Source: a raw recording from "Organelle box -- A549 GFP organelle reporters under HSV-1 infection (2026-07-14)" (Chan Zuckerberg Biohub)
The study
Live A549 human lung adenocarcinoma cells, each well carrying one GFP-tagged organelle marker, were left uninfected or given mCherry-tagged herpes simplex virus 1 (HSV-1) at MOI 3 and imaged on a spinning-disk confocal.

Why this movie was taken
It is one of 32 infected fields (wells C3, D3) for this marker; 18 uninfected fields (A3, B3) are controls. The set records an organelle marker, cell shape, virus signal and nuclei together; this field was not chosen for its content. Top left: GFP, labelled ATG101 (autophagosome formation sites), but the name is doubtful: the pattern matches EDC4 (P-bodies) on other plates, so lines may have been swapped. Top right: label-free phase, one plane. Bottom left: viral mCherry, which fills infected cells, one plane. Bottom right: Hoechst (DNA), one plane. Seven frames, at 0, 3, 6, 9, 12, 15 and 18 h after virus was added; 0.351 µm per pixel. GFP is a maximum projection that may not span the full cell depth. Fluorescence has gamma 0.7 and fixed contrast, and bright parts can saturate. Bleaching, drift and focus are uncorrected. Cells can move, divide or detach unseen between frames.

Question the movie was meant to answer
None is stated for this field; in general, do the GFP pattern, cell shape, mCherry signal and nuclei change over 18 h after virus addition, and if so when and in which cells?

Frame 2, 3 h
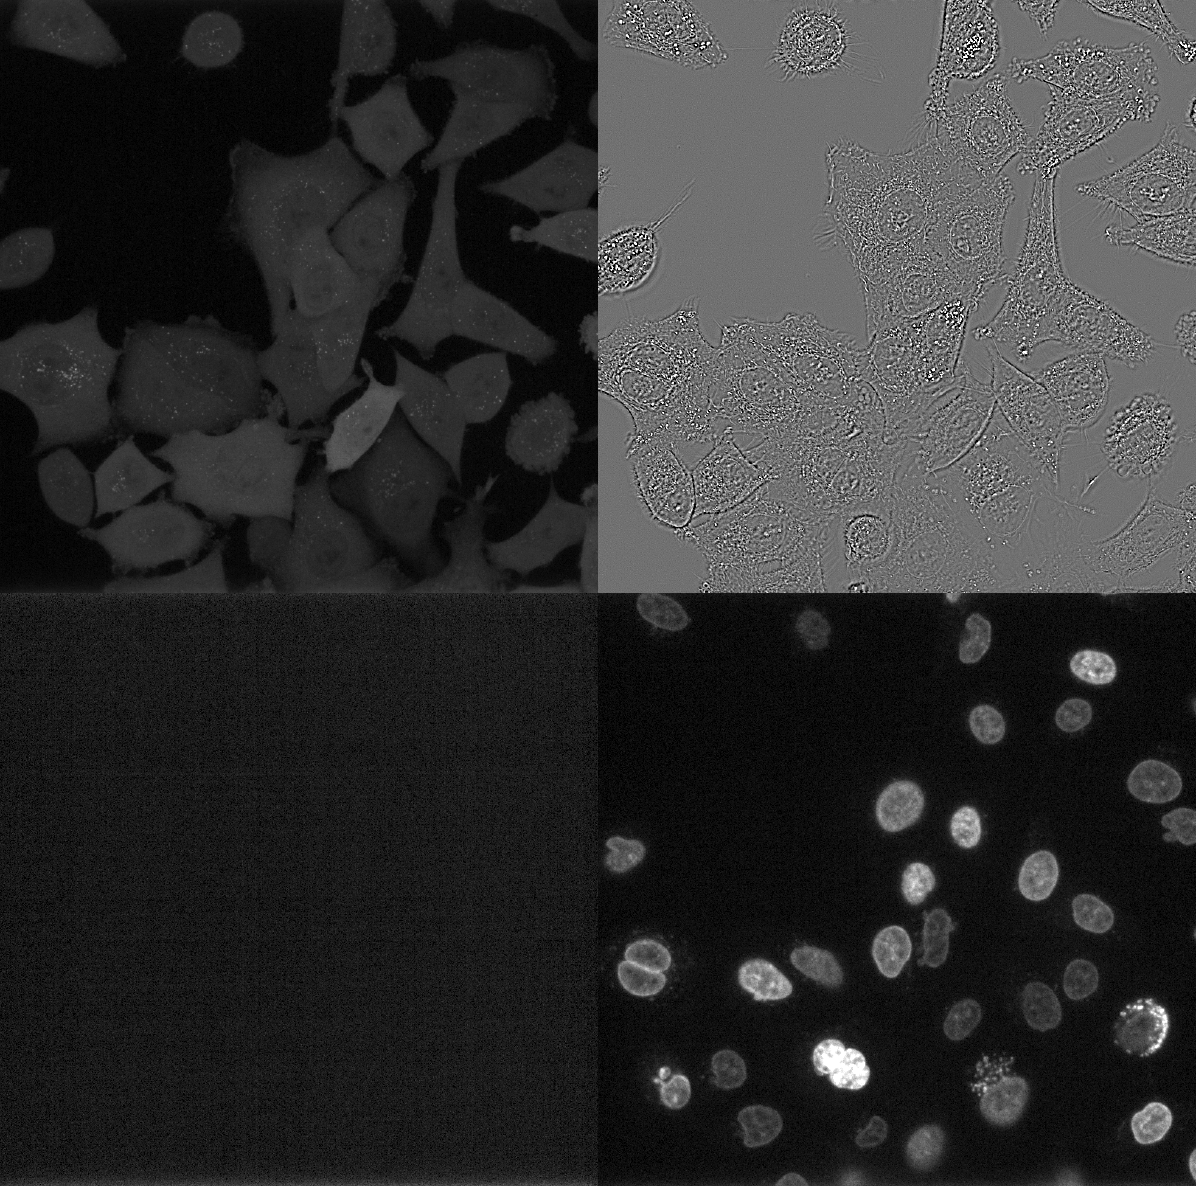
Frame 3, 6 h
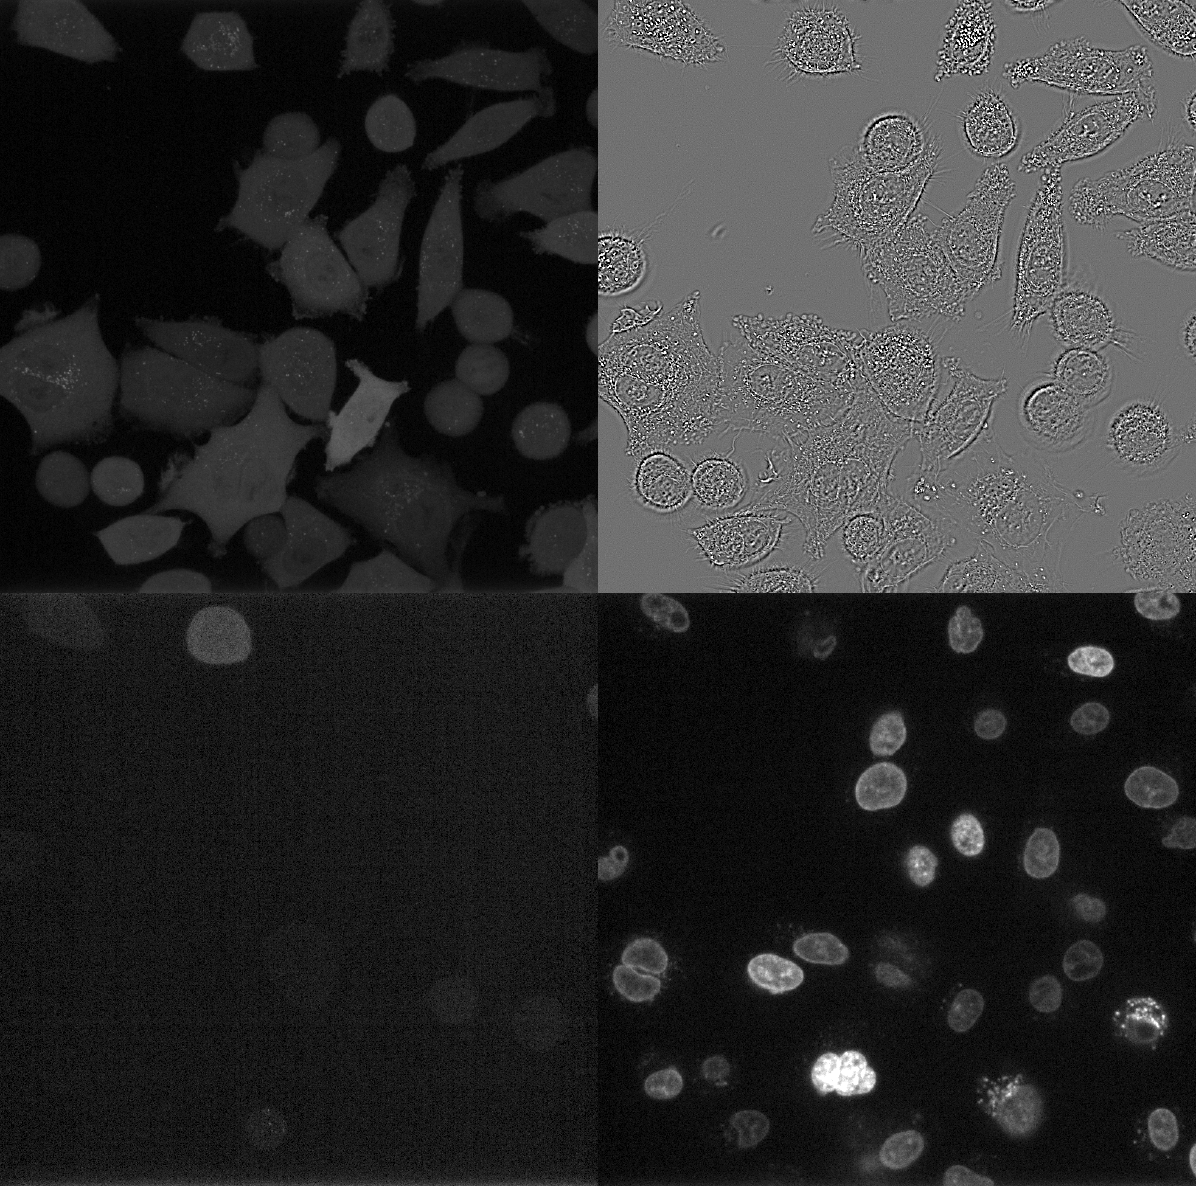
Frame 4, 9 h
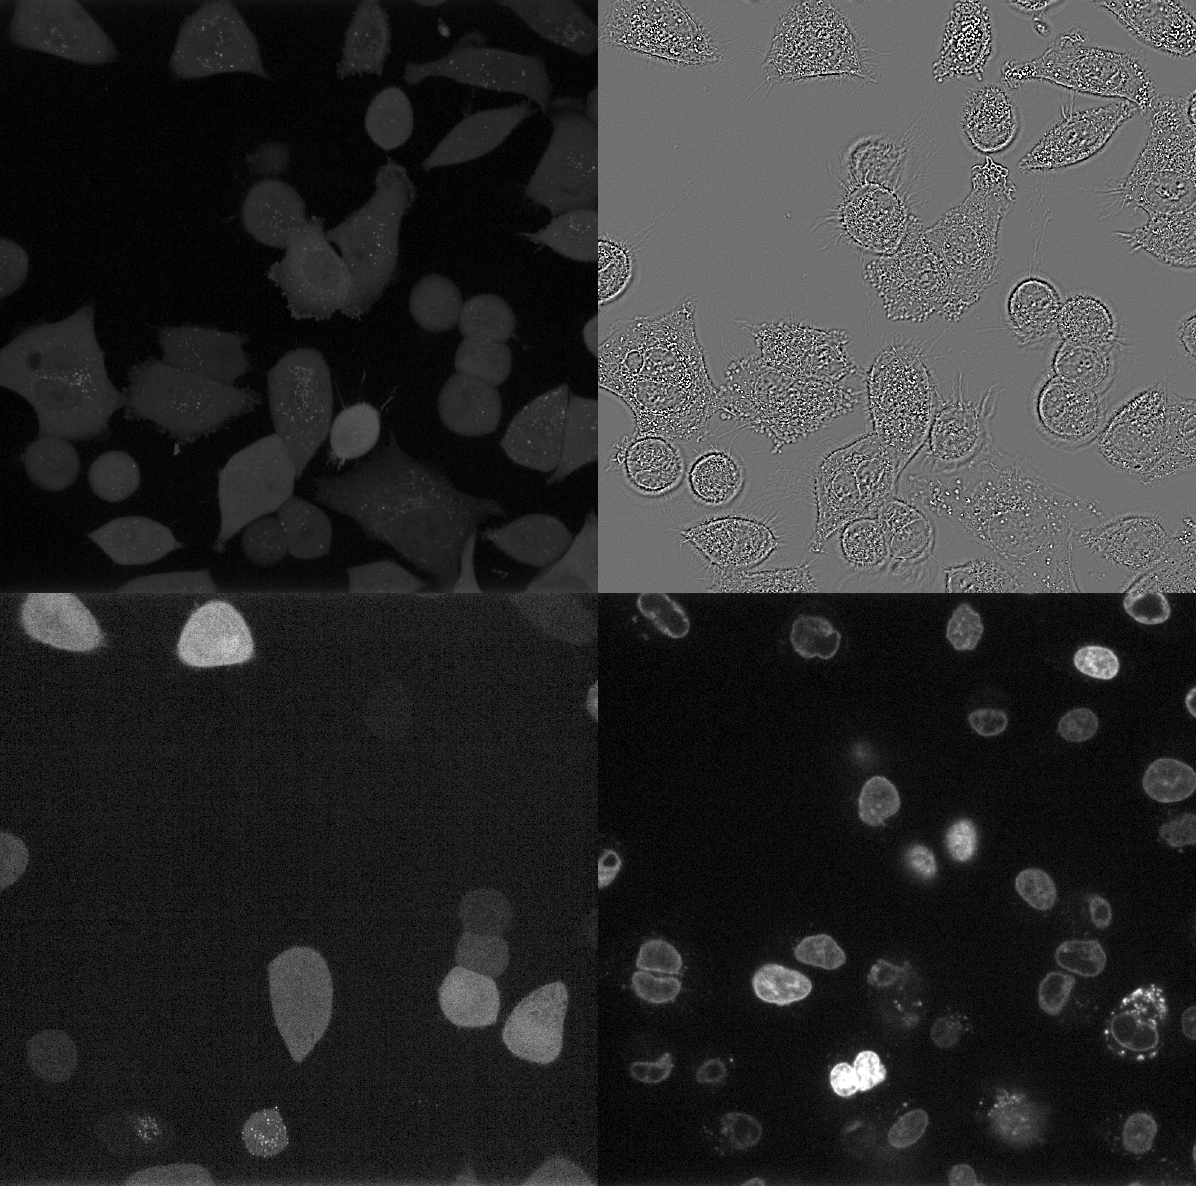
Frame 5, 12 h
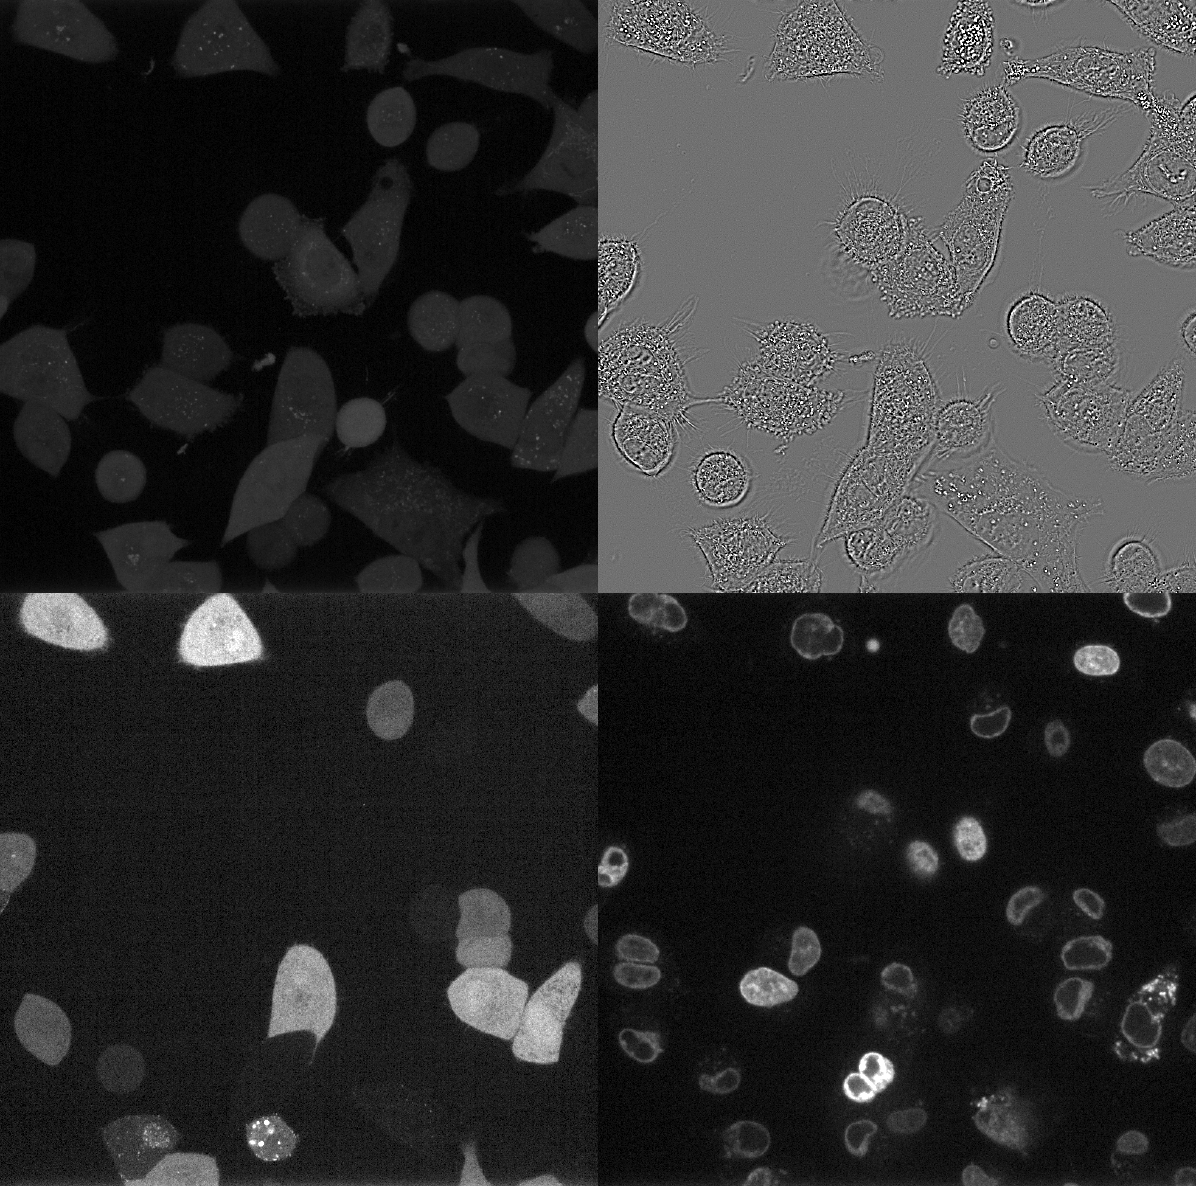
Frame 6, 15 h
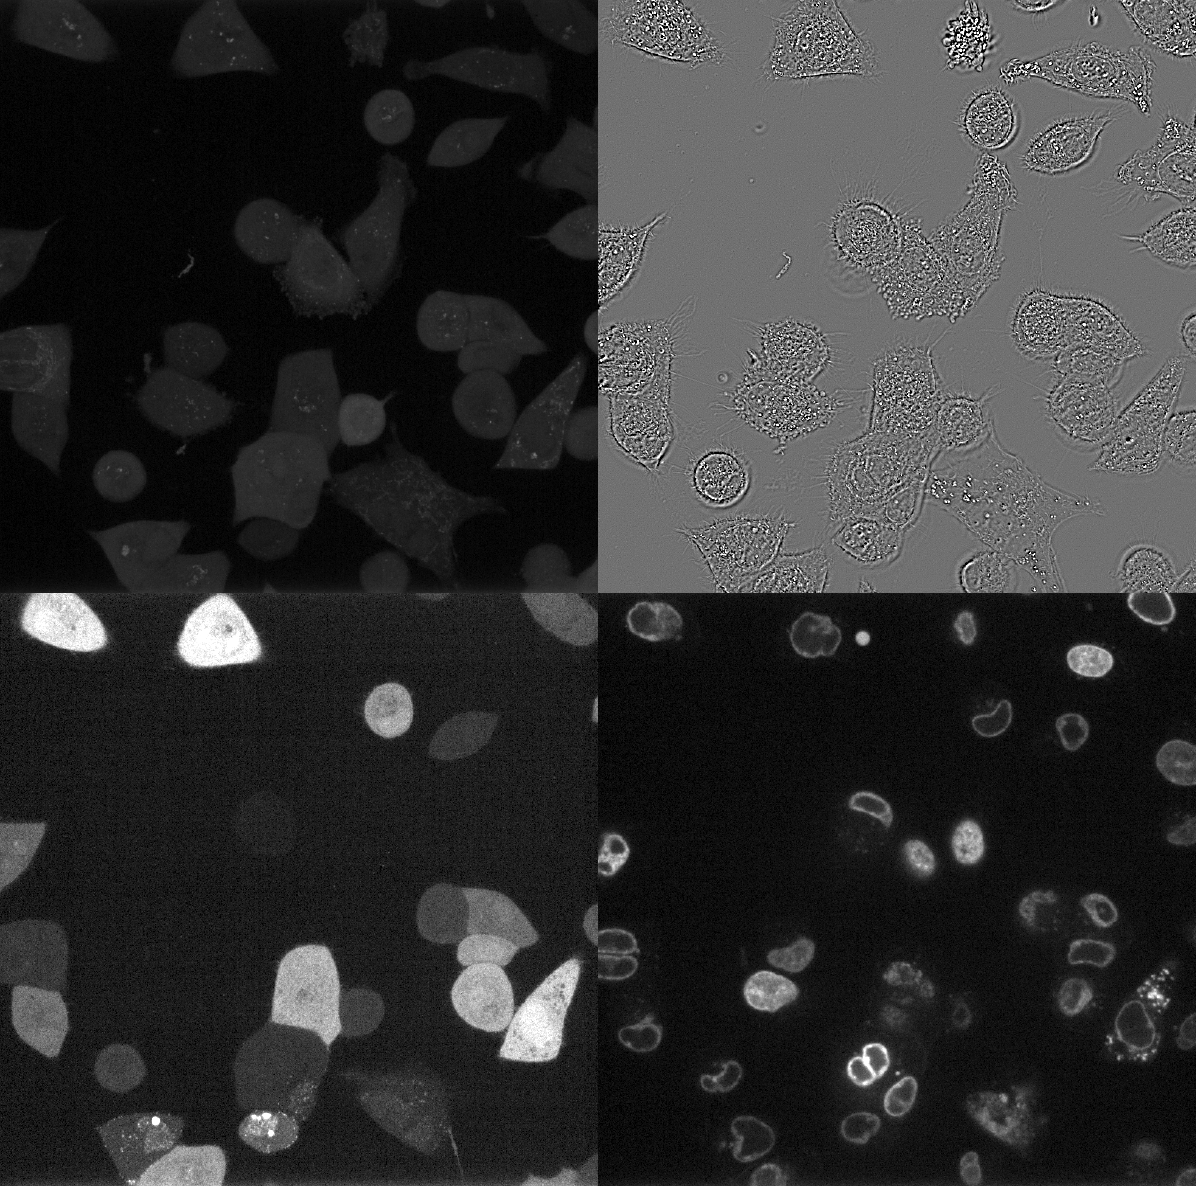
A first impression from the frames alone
Rounded cells regain adhesion as viral reporter expression rises. Frames: the upper cell balls up by 3 h and flattens by 6-9 h as mCherry appears; the granule-laden cell re-spreads by 9 h; the spindle cell is round at 12 h and re-spread with mCherry at 15 h; the small cell stays round from 9 to 15 h, then becomes a wedge as mCherry rises at 18 h. Established: HSV-1 rounding is usually treated as progressive cytopathic effect. Inference: early rounding and viral gene expression may be separable phases, with a transient loss of adhesion or a contractile state that a later viral product or cell recovery relieves. The same order in cells starting hours apart favours a cell-intrinsic infection clock over a shared handling shock.

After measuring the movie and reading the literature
Some virus-infected cells round, then partly flatten
After herpes virus is added, many lung cells shrink into balls, and roughly 20 of 54 rounded cells picked by eye in four fields later became angular or flatter, nearly all with the viral reporter visible, but most stayed round and no link to the reporter's switch-on was detected.

A cell that lets go of its substrate after infection is usually read as a cell on its way to dying. The four named cells do something less final. The upper cell is spread at 0 h, a ball at 3 h (3020 px, circularity 0.98) and flat by 9 h (5405 px, 0.84) while its mCherry climbs from 4 to 126 grey levels. The granule-laden cell, the spindle and the small bright cell follow the same order at 6-9 h, 12-15 h and 15-18 h. The spindle's recovery is slight, and the small cell's wedge was judged by eye only. The observation stands, 4 of 4.

The proposed link to viral expression fares worse. Aligned to the first detectable mCherry, isolated cells stopped being round in 1 of 19 intervals across onset, against 3 of 14 before and 7 of 26 after. Cells round at onset kept a median area ratio of 1.01 three hours later and 1.07 six hours later. Numbers are small and touching cells are left out, so a link lagging by several hours is not excluded.

Nor is recovery the rule. By eye, about 9 of 15 rounded cells here became angular, and about 20 of 54 over four infected fields in two wells, one of them without visible mCherry. Two neighbours stayed at circularity 0.97-1.00 for 12 h while mCherry rose. Uninfected cells in two fields spread, with no sustained rounding; they cannot show whether re-spreading needs virus.

What is seen is that rounding accumulates before the reporter is visible (0.18 at -9 h, 0.57 at onset) and is undone in a minority. Differing start times argue against one handling shock. Cause, adhesion, contractility and an infection clock are untested, and no mock inoculum is documented. mCherry onset is a detection threshold, and since most tracked cells turn red, any later shape change will seem to follow it.

Could the data processing make this? The GFP maximum projection hides height and cannot tell a lifted cell from a contracted one. Gamma and saturation distort mCherry size but not its order. Three-hour sampling may hide brief shape changes, identity swaps or the true order. Single-plane mCherry shows the same balls and wedges, so projection alone did not create the outlines.

No paper accompanies the record. The nearest one opened, PMC6249643, cites vaccinia-infected cells that round early and flatten late but shows no such reversal for HSV-1. PMC5215335 shows HSV-1 pUL7-pUL51 stabilising focal adhesions. What remains new is partial reversal of rounding in some HSV-1-treated A549 cells, a modest new case of a known kind. Frequent imaging with adhesion labels and a mock inoculum would decide it.

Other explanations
1. Infection-timed re-spreading driven by a later viral product (the reader's view), about 15%. For: the four named cells and some in D3_3 and D3_0 change within about 0-6 h of first mCherry, at different clock times. Against: 1/19 across onset; median area flat (1.01, 1.07, 0.97); about 34 of 54 rounded cells stay round; one re-spreads without visible mCherry; mCherry rises in most tracked cells, so later shape change will appear to follow it.
2. Crowding or neighbour contact deforming a ball, about 10%. It may explain the triplet and the small bright cell beside the teardrop. Against: the isolated upper cell, the spindle and a D3_0 cell (2472 px, 0.98 at 6 h; 3856 px, 0.51 at 12 h).
3. Shared handling or temperature shock with recovery, about 5%. Against: rounding starts anywhere from 3 to 18 h and controls do not round. A matched mock inoculum is not documented.
4. Mitotic rounding, about 3%. Against: rounding can last 6-9 h and no division is seen in the named cells.
5. Outline, identity or projection error, about 2% for the named four: it spoils at least two of five automatic events, and a 3 h gap could hide an identity swap.

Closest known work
Nearest in kind: PMC6249643 (opened), live holo-tomography of HSV-1, vaccinia and rhinovirus. It reports HSV-1 cytopathic effect from 8-10 h, no volume oscillation with HSV, and cites vaccinia work in which cells round early and flatten late. Same: live single-cell shape change, and round-then-flatten for vaccinia. Differs: that sequence is for another virus; HSV-1 in HeLa shows no such reversal in the passages read.
PMC5215335 (opened): HSV-1 pUL7-pUL51 localises to focal adhesions, stabilises them and delays rounding. Same: a viral product supporting adhesion. Differs: fixed mutant comparison, no re-spreading in the passages read.
PMC2794559 (opened): vaccinia cells contract about 2-3 h before the YFP-A3 signal, dependent on F11, and migrate. Same: contraction before reporter. Differs: poxvirus.
PMC2882321 (opened): ICP0 dismantles microtubules; a possible cause of shape change, untested here.
PMC10374626 (opened): fixed HSV-1 single-cell states; a smaller, rounder HeLa subpopulation is later in infection. No tracking of shape reversal in the passages read.
PMC5425256 (abstract only): vaccinia contraction through RhoC-ROCK from 2 h.
Left as new: partial reversal of rounding in a minority of HSV-1-treated A549 cells.

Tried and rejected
Nuclear-seeded watershed merged too many touching cells and was discarded; distance-based outlines (refined) were used with border, contact and area-ratio filters. The area-ratio filter (0.5-2) and contact filter drop touching cells and could miss large re-spreading. The transition table in a check was wrong (its mCherry condition was never applied) and was replaced by a check, which itself stopped on an empty control frame after printing that table. Touching cells were read by eye from strips: unblinded, cells picked for being rounded, counts approximate. No statistical test was run: cells in one field, and possibly overlapping fields, are not independent. Phase was not quantified. The last planned literature search was refused for lack of budget.

